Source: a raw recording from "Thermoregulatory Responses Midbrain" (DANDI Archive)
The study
The authors warm larval zebrafish with a laser whose power follows a random wave, image neuronal calcium one plane at a time by two-photon microscopy, and track the tail, to study thermoregulatory responses in the midbrain.

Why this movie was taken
It is one of many plane-by-plane recordings of activity during fluctuating temperature, not chosen for what it shows. Fish 24, 7 days old, mitfa-/-, presumably head-fixed; plane 10 of 30 of a field labelled ventral midbrain, which can include adjoining cerebellum and hindbrain. Nuclear GCaMP6s (elavl3:H2B) marks neurons: each dot is a nucleus, brighter as calcium rises. The vglut2a-mCherry channel is not shown. Left: fluorescence. Right: rise above each pixel's 30th percentile, scaled by photon noise; speckle is noise, and movement or focus drift can show. Temperature starts at 22.2 °C, is about 25 °C by 40 s, peaks at 26.8 °C near 105 s, then fluctuates mostly between 25 and 26.6 °C, with a dip to 24.4 °C near 455 s. The clip covers 0 to 490.3 s in 168 frames, about 2.9 s apart, each averaging 7 raw frames, so fast events are blurred. Pixels 1.04 µm. Rigid drift correction up to 1 µm; bleaching uncorrected; orientation may be rotated or mirrored. Signal in the first seconds may reflect scan onset.

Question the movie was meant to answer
Which neurons in this plane, if any, change their calcium signal as temperature fluctuates, when, and where?

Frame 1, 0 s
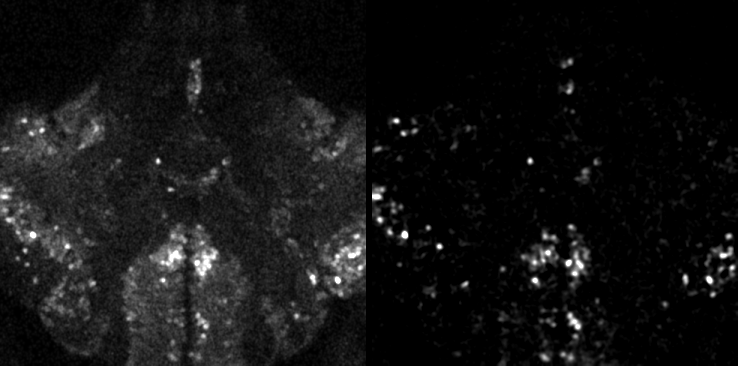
The system is the brain of a 7-day-old zebrafish, cut optically through ventral midbrain and perhaps adjoining hindbrain. Densely packed neuronal somata surround dimmer zones that are probably neuropil, where a nuclear sensor shows little. When a neuron fires, calcium enters and spreads to its nucleus, where H2B-GCaMP6s brightens, then fades over seconds, so the signal is a smoothed record of spiking. In other larval zebrafish work, trigeminal and somatosensory neurons detect heat, and hindbrain circuits turn temperature and its rate of change into ON, OFF and adapting responses that shape swimming. Warming will test whether neurons here follow temperature, its change, or the swimming it provokes.

At 22.2 °C, before much warming, activity is already patchy: nuclei on both sides of the midline in the paired medial territory, lateral groups on both sides, a small midline column and a few isolated neurons stand above their own low baselines, while most of the plane is quiet. These cells could be spontaneously active, cool-preferring, or responding to scan onset; unbleached sensor may add to the early signal. The close-up shows strong nuclei beside weak ones, so neighbours differ. One frame cannot establish temperature tuning; the coming rise can test it.

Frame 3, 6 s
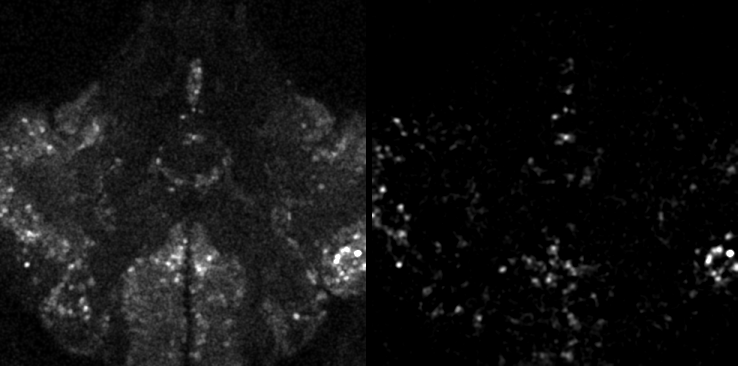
Neurons in the paired medial territory lose much of their early calcium signal while the fish warms fast, from 22.2 to above 23 °C, and one lateral group stays active. The medial nuclei on both sides of the midline fade in two steps, at 3 and 6 s, a pace that fits calcium clearance and slow GCaMP6s decay after firing has dropped. Scan onset probably explains much of it: five other larvae recorded the same way show a similar opening fade, including one still at 22.2 °C. Warming could also be silencing cooling-sensitive "OFF" neurons here, which later cooling can test. Bleaching alone would not spare the lateral cluster, where different nuclei now dominate a ring of strong cells, suggesting that activity shifts among neighbours there.

Taking the narrowing hindbrain side as posterior, a few nuclei also brighten at the midline by 6 s, between the small midline column and the arc of cells ahead of it, while an isolated bright nucleus beside that arc dims. These could be newly firing neurons, but a slight focus shift could also swap nuclei in and out of the plane.

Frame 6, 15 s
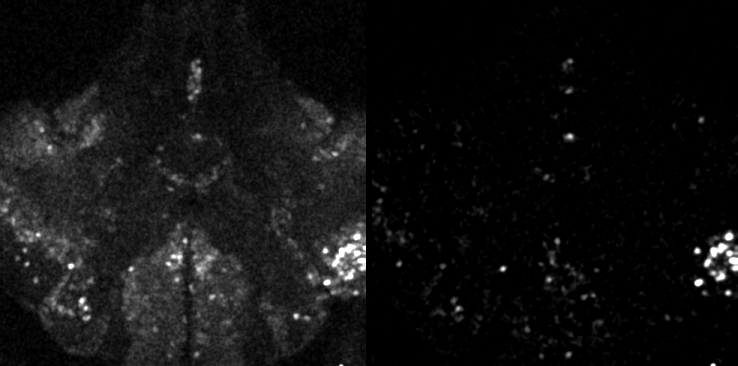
Neurons in the one lateral group that stayed active now raise their nuclear calcium strongly together, while most of the plane falls quieter. The ring of active cells changes little until 9 s; by 12 s separate nuclei around its edge switch on, and by 15 s these and many cells within the group are brighter still. The strongest nucleus at 6 s dims as its neighbours rise, so recruitment differs from cell to cell. A uniform gain or focus change is unlikely, because other landmarks stay in place while the medial territory and opposite lateral band fade, though local tissue movement could contribute.

Temperature has climbed fast to 23.8 °C by 10 s and is now levelling off, so these neurons could be answering the rise late, or the slackening of warming. A spontaneous burst fits equally well, but swimming does not: the tail is still. No matching surge appears on the other side. At the midline, nuclei just behind the arc peak around 9 s and then mostly decay, consistent with a brief bout of firing.

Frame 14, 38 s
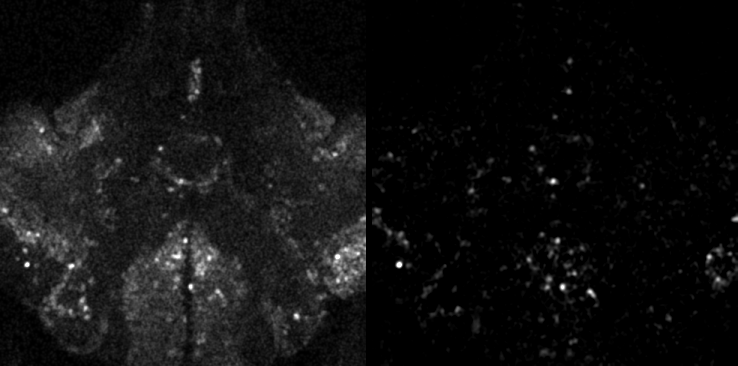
The lateral group's burst peaks near 18 to 21 s, while temperature is flat at 23.9 °C, and ends as warming resumes, so these neurons do not simply report warmth. Their nuclei weaken slightly by 23 s, fall steeply by 26 s, and leave a faint ring by 29 s that persists. One nucleus at the group's near edge outlasts most neighbours, fading only after 26 s. Such a fall over several seconds fits calcium clearance and slow GCaMP6s decay after firing drops. The tail stays still, so swimming did not drive the burst. An adapting response to the early fast warming, release as warming paused, or a spontaneous burst remain possible; only repeats would separate them.

As temperature nears 25 °C, scattered medial neurons regain modest signal by 35 to 38 s, led by a nucleus beside the midline that has strengthened since about 12 s. An isolated lateral nucleus on the opposite side also brightens. These are candidate warm-driven cells. Around the midline arc, new nuclei appear behind as one there, still bright at 18 s, fades, so slight tissue movement may contribute.

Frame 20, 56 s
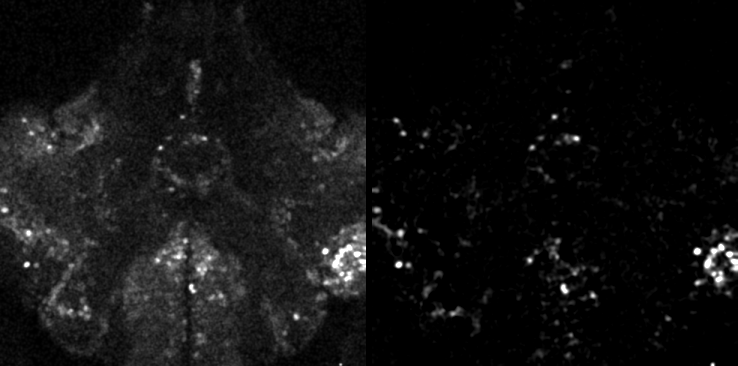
The lateral group fires a second coordinated burst, and this one begins as temperature falls, from 25.0 °C at 40 s to 24.3 °C at 50 s. The ring stays faint until 44 s. A nucleus at the near edge and many ring cells then brighten at 47 s, and the group is strongest at 56 s, just after the temperature minimum. The edge nucleus dips at 50 to 53 s and returns at 56 s, so neighbours are recruited together but fire on their own schedules. A response to rising temperature is therefore unlikely here; cooling, recurrent excitation or a spontaneous rhythm could each drive it, while swimming cannot, because the tail is still. Several medial nuclei near the territory's posterior tip, on both sides, also peak around 50 s and then dim, which makes them candidates for a cooling response.

Elsewhere, a few nuclei in the opposite lateral territories brighten from 50 to 53 s, far more weakly. The nucleus beside the midline keeps strengthening through the cool dip, so warmth alone does not drive it. Around the midline arc, signal fades ahead and grows behind as a fuller ring appears, so a slight focus shift may contribute.

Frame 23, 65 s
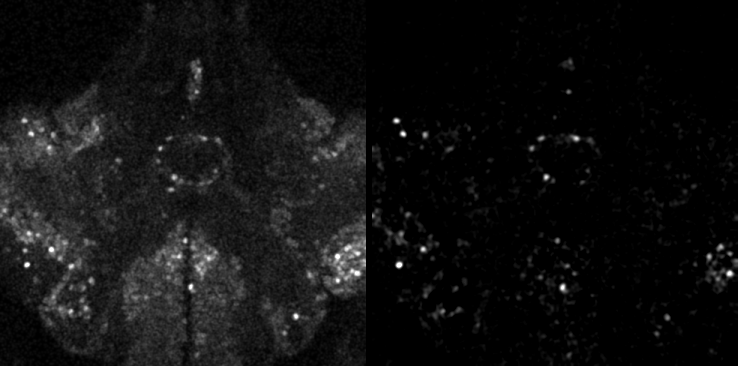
The lateral group's second burst ends as the fish rewarms, from 24.3 °C at 50 s to 25.0 °C at 65 s, just as the first ended when warming resumed. Both bursts therefore argue against a response to warmth, and fit better a response to paused or falling temperature, though two cases could be coincidence. The ring stays strong at 59 s, weakens at 62 s and is mostly faint by 65 s, a pace consistent with calcium clearance and slow sensor decay after firing drops. The near-edge nucleus, which outlasted most neighbours in the first burst, now fades first, while one nucleus on the far side brightens as the others fall. The order of shutdown is therefore not fixed, though focus may affect single nuclei. The medial nuclei that peaked near 50 s also dim as it warms.

The isolated opposite nucleus and the one beside the midline stay active. Two opposite-side nuclei farther back strengthen by 62 to 65 s. A nucleus ahead of the midline ring appears at 59 s and persists, but the ring sharpens and the opposite band's texture changes, so a focus shift could explain these gains.

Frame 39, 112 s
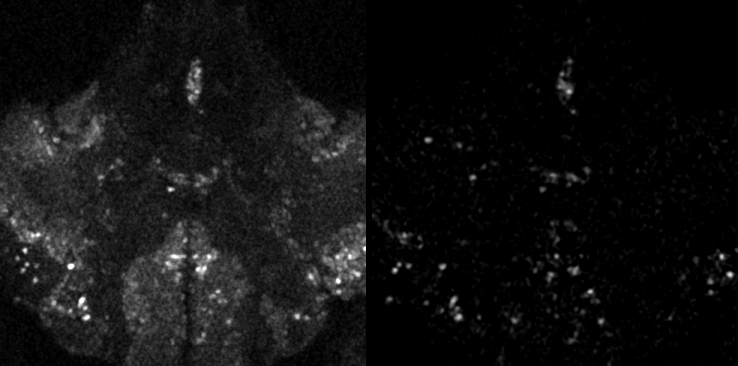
The lateral group fires a third coordinated burst, peaking at 91 to 94 s while temperature is flat near 24.9 °C, and it decays as the fish then warms abruptly to 26.8 °C at 105 s. One nucleus flares at 79 to 82 s, a few return by 88 s, and most of the group is active from 91 to 97 s. By 103 s the burst is weak, and only a few nuclei remain strong at 112 s. The three peaks, near 20, 56 and 94 s, are 35 to 38 s apart, which suggests an intrinsic rhythm, but each also ends as warming takes hold.

Medial nuclei near the posterior tip, on both sides, sink to their lowest signal during the abrupt warming and brighten strongly by 112 s as temperature starts to fall, again behaving like cooling-sensitive cells. The neuron beside the midline fades by 73 s while temperature holds near 25 °C, so it is not a sustained warm cell. The tail moves most of the whole clip at 100 to 110 s. Over these seconds the midline ring loses its rear and becomes a front arc, as the column behind fills in, so tissue probably moved through the focal plane, and single-cell gains at 112 s are less certain.

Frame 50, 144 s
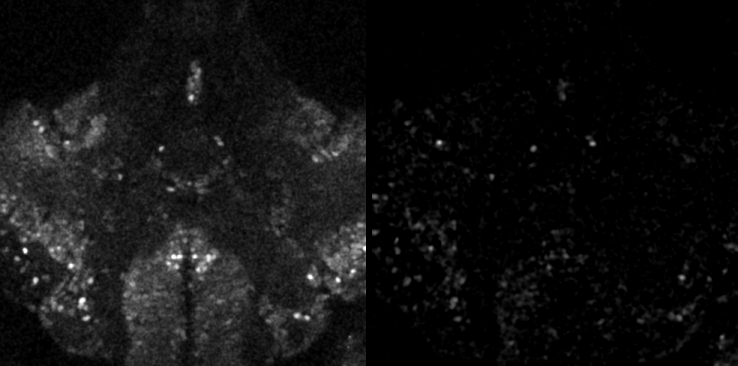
Medial neurons near the posterior tip of their territory, on both sides of the midline, follow falls in temperature. They stay bright to 117 s as temperature drops from 26.8 to 25.7 °C, dim from 126 to 132 s after it climbs back to 26.6 °C, and brighten again from 135 to 144 s as it falls once more. This reversal, with the midline arc much the same from 120 to 138 s, favours cooling-driven firing over drift. A nucleus in the lateral group does the same, near 117 and 138 s.

The lateral group as a whole does not: its neurons weaken to a few edge nuclei by 123 to 129 s and stay low through both falls. No burst comes near 130 s either, where the earlier spacing predicted one, so a fixed rhythm also looks less likely.

On the opposite side, two neighbouring anterior nuclei vanish at 117 s as other cells appear beside them, regain strong signal from 129 to 138 s, then fade. A nucleus near the lateral edge flares at about 138 s. The 117 s exchange, and the new nuclei behind the midline arc with diffuse gains at 144 s, probably reflect tissue moving through the focal plane.

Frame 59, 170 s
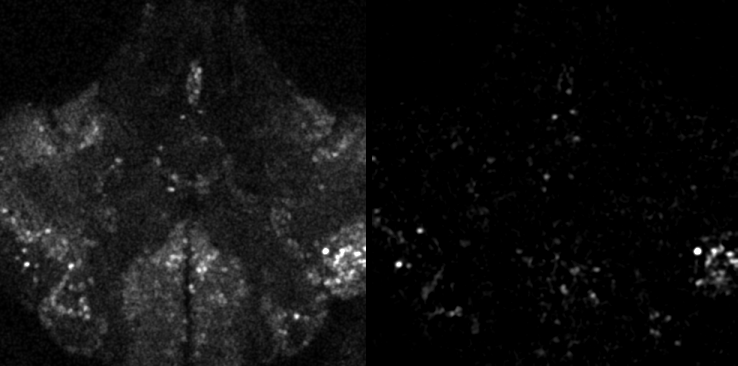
The lateral group lights up a fourth time. Its nuclei stay low from 144 to 164 s; by 170 s many are strong, including a very bright one at the near edge. At the same step the midline arc, the medial nuclei and the opposite lateral pattern all change back toward their appearance in the first 100 s, so the early depth has come back into focus. The group was quiet at that depth around 41 to 44 and 70 to 76 s, however, and most of its nuclei now exceed those levels, so refocusing alone does not explain the signal and real firing is likely. Temperature has just slipped from 26.3 to 25.9 °C, while tail movement is brief at most.

Medial nuclei near the posterior tip dim at 156 to 161 s as temperature climbs, and recover partly by 167 s as it slips, continuing their cooling pattern. One nucleus behind the arc peaks at 153 s and fades by 159 s, consistent with brief firing. Opposite lateral neurons also lose most of their modest 147 s signal by 159 to 164 s.

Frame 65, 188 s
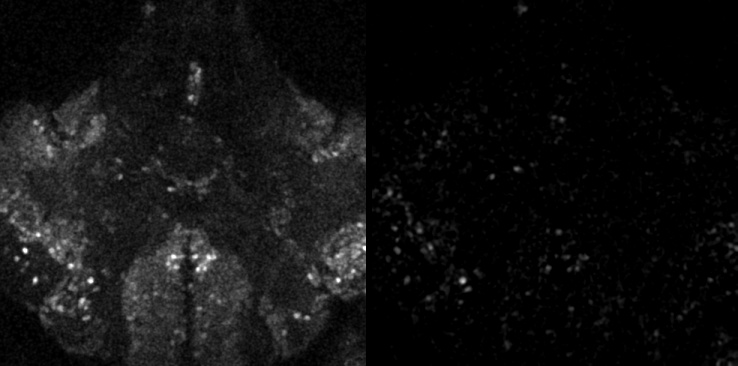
Medial neurons near the posterior tip, on both sides, brighten again by 182 to 185 s as temperature falls from 26.1 to 25.3 °C, and fade by 188 s as it levels off. Many nuclei of the lateral group rise modestly with them from 182 to 185 s and then weaken, while the midline arc changes little. That small joint wave fits a shared response to cooling, or an input that cooling recruits; the tail is still.

The lateral group's fourth bright episode ended just before, too abruptly to be explained by neurons falling silent alone. Its nuclei stay strong through 173 s, then most drop by 176 s, and the very bright near-edge nucleus dims sharply in that single step. Nuclear calcium and GCaMP6s normally decay over several seconds, as in this group's earlier bursts. The midline arc regains its front rim at the same step, so the brain probably moved back to another depth, cutting short the view of cells that were really firing. The opposite lateral band gains diffuse signal from 182 s and keeps it at 188 s, which could be independent firing or residual drift.

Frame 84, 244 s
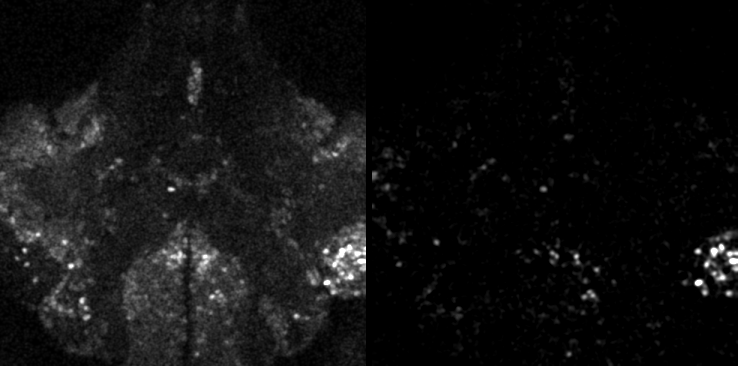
The lateral group fires a new coordinated burst at 244 s, its clearest since the 91 to 97 s burst. Its neurons show little signal from 197 to 217 s; then signal builds from 238 s and many nuclei across the group are very bright together by 244 s. Focus changes too: the isolated nucleus ahead of the midline arc is missing from 197 to 235 s and returns at 244 s. Yet it was also in view at 188 s, when the group was far dimmer, so refocusing alone probably cannot explain the surge. The burst starts after slow cooling but peaks while temperature rises to 26.2 °C, so cooling alone does not set it.

Medial neurons near the posterior tip fit temperature better. They are lowest at 220 s, after warming to 26.1 °C, bright from 226 to 238 s as it drops to 25.5 °C, and low again by 244 s, while medial cells on the group's side stay active. In the opposite posterior lateral territory a cluster does the reverse, brightening at 220 s, at the end of that warming. Farther forward on that side, nuclei stay active from 197 to 235 s, then mostly dim at 244 s, when the focus change may contribute.

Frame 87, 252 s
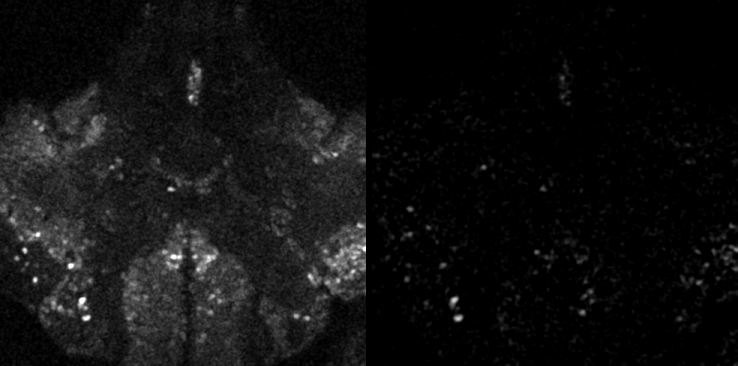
The lateral group's burst ends, and its neurons probably really do stop firing. Their nuclei are still strong at 247 s, weaken sharply by 250 s and are faint by 252 s, a graded fall that fits calcium clearance and slow sensor decay. The midline arc changes only slightly and the isolated nucleus ahead of it stays in view, so a large focus shift is unlikely, which also strengthens the case that the 244 s surge was firing. The near-edge nucleus outlasts most neighbours, as in the first burst but not the second. The burst dies at about 26.2 °C, after rewarming, as several of the earlier ones did.

The medial neurons on the same side fade over these seconds too, leaving one small anterior cluster weakly active. The cooling-sensitive medial nuclei near the posterior tip are already at their low point at 247 s, so they and the lateral group do not share all their drive.

On the opposite side, two neighbouring anterior nuclei brighten at 250 s and stay bright. They may be the pair active from 129 to 138 s. Their rise as the lateral group falls could reflect alternation, independent firing or slight local movement.

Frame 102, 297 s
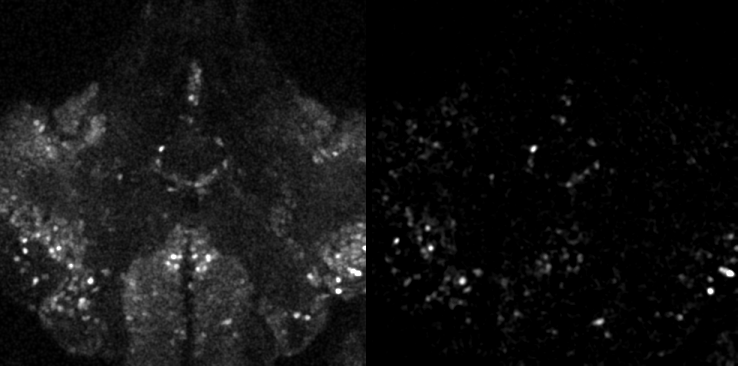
The medial neurons fire each time temperature falls in this interval, and the lateral group joins more modestly. As temperature drops from 26.2 to 25.7 °C, medial nuclei on both sides and many lateral nuclei regain signal at 255 to 258 s; both populations largely fade by 276 to 282 s. As it drops again, from 26.1 to 25.4 °C, the medial nuclei near the posterior tip climb from a low at 288 s to more than double by 297 s, and an isolated medial nucleus on the lateral group's side flares with them. Cooling is therefore a likely shared drive. The opposite anterior pair stays bright through the first rise and fall, so the alternation I suggested at 252 s now looks unlikely.

By 288 s that pair has faded as other nuclei appear beside it, much as at 117 s, and the midline arc gains bright rear cells, becoming a fuller ring by 297 s. The brain has probably shifted through the focal plane, so the opposite band's gains may be newly exposed neurons. Of the very bright cells at the lateral group's anterior edge, at least one also brightened in earlier coolings, so it is probably firing; the others may have come into view with the shift.

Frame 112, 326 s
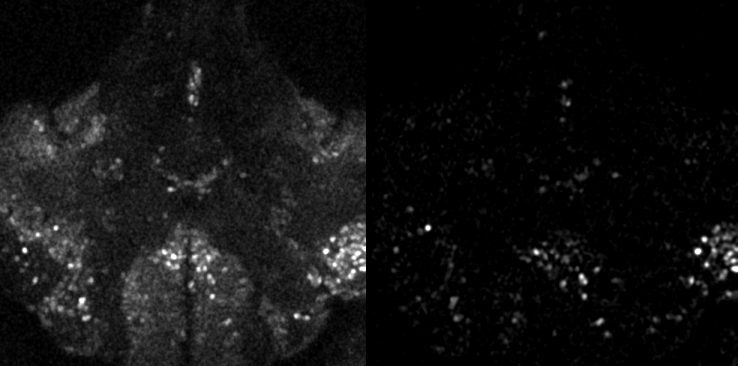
Medial neurons on both sides of the midline and the lateral group fire strongly together as temperature drops from 26.0 °C at 315 s to 25.2 °C at 325 s. Both populations are mostly quiet at 317 to 320 s. By 326 s many nuclei across the lateral group are very bright, while the medial cells rise more weakly, with the strongest new ones on the group's side. The medial nuclei near the posterior tip, which dimmed during the rewarming near 305 s, again roughly double, so falling temperature is the likeliest trigger for them and a plausible shared drive for the lateral group. The tail moves briefly between 310 and 340 s, so a motor contribution to the lateral burst cannot be excluded. The midline structure is a front arc before and during the surge, so a large focus change is unlikely to explain it.

The few bright cells at the lateral group's anterior edge persist to 311 s; one then fades by 323 s as the midline ring loses its rear and an opposite anterior pair reappears. This exchange supports a newly exposed neuron there, and weakens my reading of that pair as sustained firing. One medial nucleus across the midline brightens by 311 s and stays bright through this shift, so it probably began firing before the burst.

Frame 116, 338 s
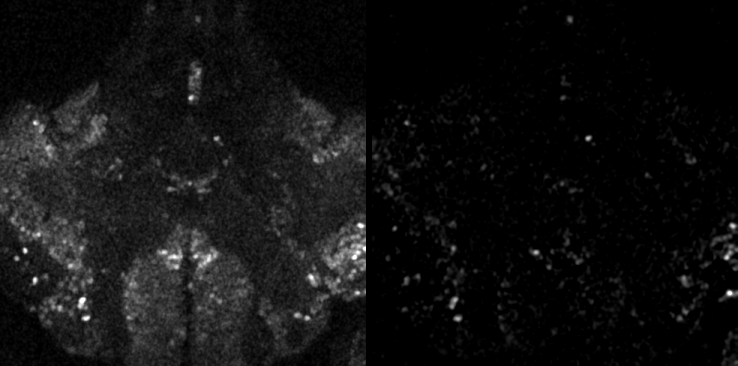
The medial neurons stop firing as temperature recovers, while the lateral group's burst outlasts them. Medial nuclei on both sides of the midline fade from 329 s and are nearly gone by 335 s, as the fish rewarms from 25.2 to 25.8 °C; many lateral nuclei stay strong until 335 s and drop sharply by 338 s. Cooling may therefore start both populations, but the medial cells follow temperature more closely. Recurrent excitation could sustain the lateral cells, although weaker medial signals would also sink into noise sooner.

Within the group, the near-edge nucleus weakens by 332 s and is lost by 335 s, while an anterior-edge nucleus strengthens through 332 s and outlasts most neighbours. The midline arc thins gradually, so slight drift may contribute, especially at that anterior edge, where depth seemed to matter before.

Across the midline, an isolated lateral nucleus falls abruptly between 332 and 335 s as the anterior pair strengthens; focus could explain both. One nucleus behind the arc brightens by 338 s, with the same caution.

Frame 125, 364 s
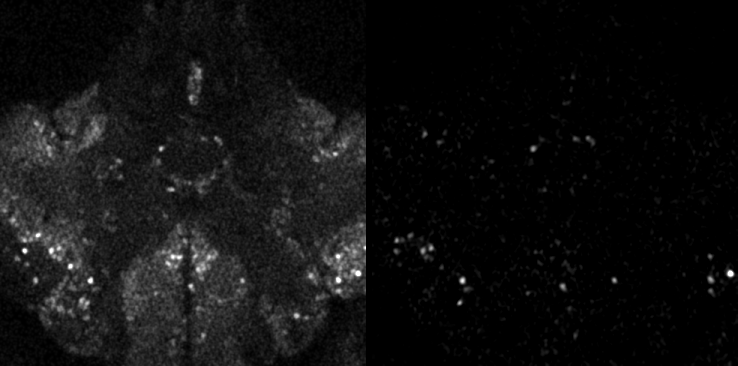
The lateral group does not fire another broad burst; its neurons settle down after the 326 s burst, apart from a weak wave at 346 to 349 s. That wave includes cells in the tissue just anterior to the group on the same side, while temperature is nearly flat and the tail is still, so it is probably spontaneous or partly drift.

At 341 s neurons in the posterior part of the opposite lateral territory brighten, shortly after rewarming from 25.2 to 25.8 °C, and are quiet by 344 to 346 s. The same cluster brightened at 220 s after warming, so it is a candidate warming-sensitive population, although a ring nucleus seen at 341 s returns at 364 s and a brief movement could contribute. Medial signal lingers weakly to 355 s and rises a little at 358 s after a slight cooling.

From 355 to 364 s the opposite anterior pair fades, different nuclei brighten beside it, the midline ring regains its rear, and a very bright cell appears at the lateral group's anterior edge. The same combination appeared near 288 to 297 s, so these are largely newly exposed neurons at a recurring depth.

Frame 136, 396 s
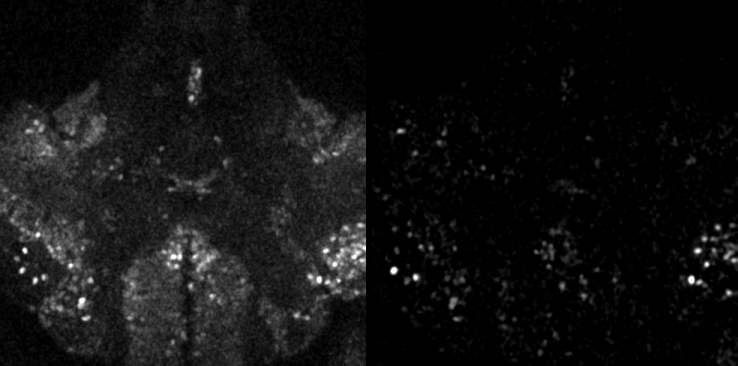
The lateral group fires another broad burst by 396 s, without a clear thermal trigger. Temperature has eased from 26.4 to 26.0 °C over the previous 15 s and is just turning upward, the tail has been still since 350 s, and the cooling-sensitive medial nuclei near the posterior tip stay at baseline, although other medial nuclei on both sides brighten weakly. This burst is therefore probably internally driven. The brain also shifts focus as it begins: the midline ring gives way to a front arc and the opposite anterior pair returns. This depth had been in view with the group quiet at 320 s, so refocusing alone probably cannot explain the surge. Gaps of roughly 80 and 70 s since the 244 s burst differ from the early spacing of 35 to 38 s.

Earlier, neurons in the opposite posterior lateral territory brighten from 376 s, peak near 379 to 382 s and fade over the next 8 s, as the band ahead of them gains signal until 385 s. A weaker gain appears in the matching tissue on the group's side. Temperature had just warmed from 25.6 to 26.4 °C, so this is a third activation of that cluster soon after warming, though ring cells also change and drift may contribute.

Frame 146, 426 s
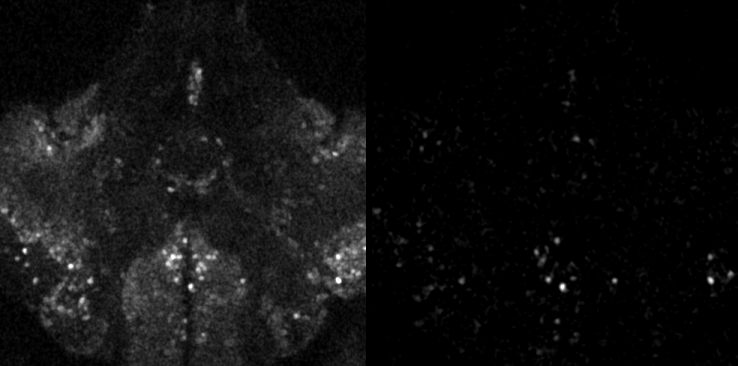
Medial neurons fire strongly as temperature falls from 26.5 °C at 400 s to 25.5 °C at 415 s, one of the fastest coolings in the clip. The nuclei near the posterior tip, low at 399 to 405 s, rise by 408 s and peak at 414 s, their largest response so far, then fade by 423 to 426 s as temperature levels. An anterior medial nucleus on the lateral group's side flares with them, as it did in earlier coolings. The lateral group shares a weaker wave at 414 to 417 s, fading by 420 s. The midline stays a front arc from 402 to 420 s, so firing is likelier than refocusing, and the tail is still from 410 s.

The lateral group's 396 s burst had already ended: most nuclei drop by 402 s, including the near-edge one, while one outer nucleus stays bright to 405 s.

By 426 s the midline ring is fuller, the opposite anterior pair has faded and a few cells at the lateral group's anterior edge brighten, as at 297 and 364 s; some are probably newly exposed neurons again. A nucleus beside the midline, visible throughout, brightens too, perhaps partly from sustained firing, since it does not follow the cooling.

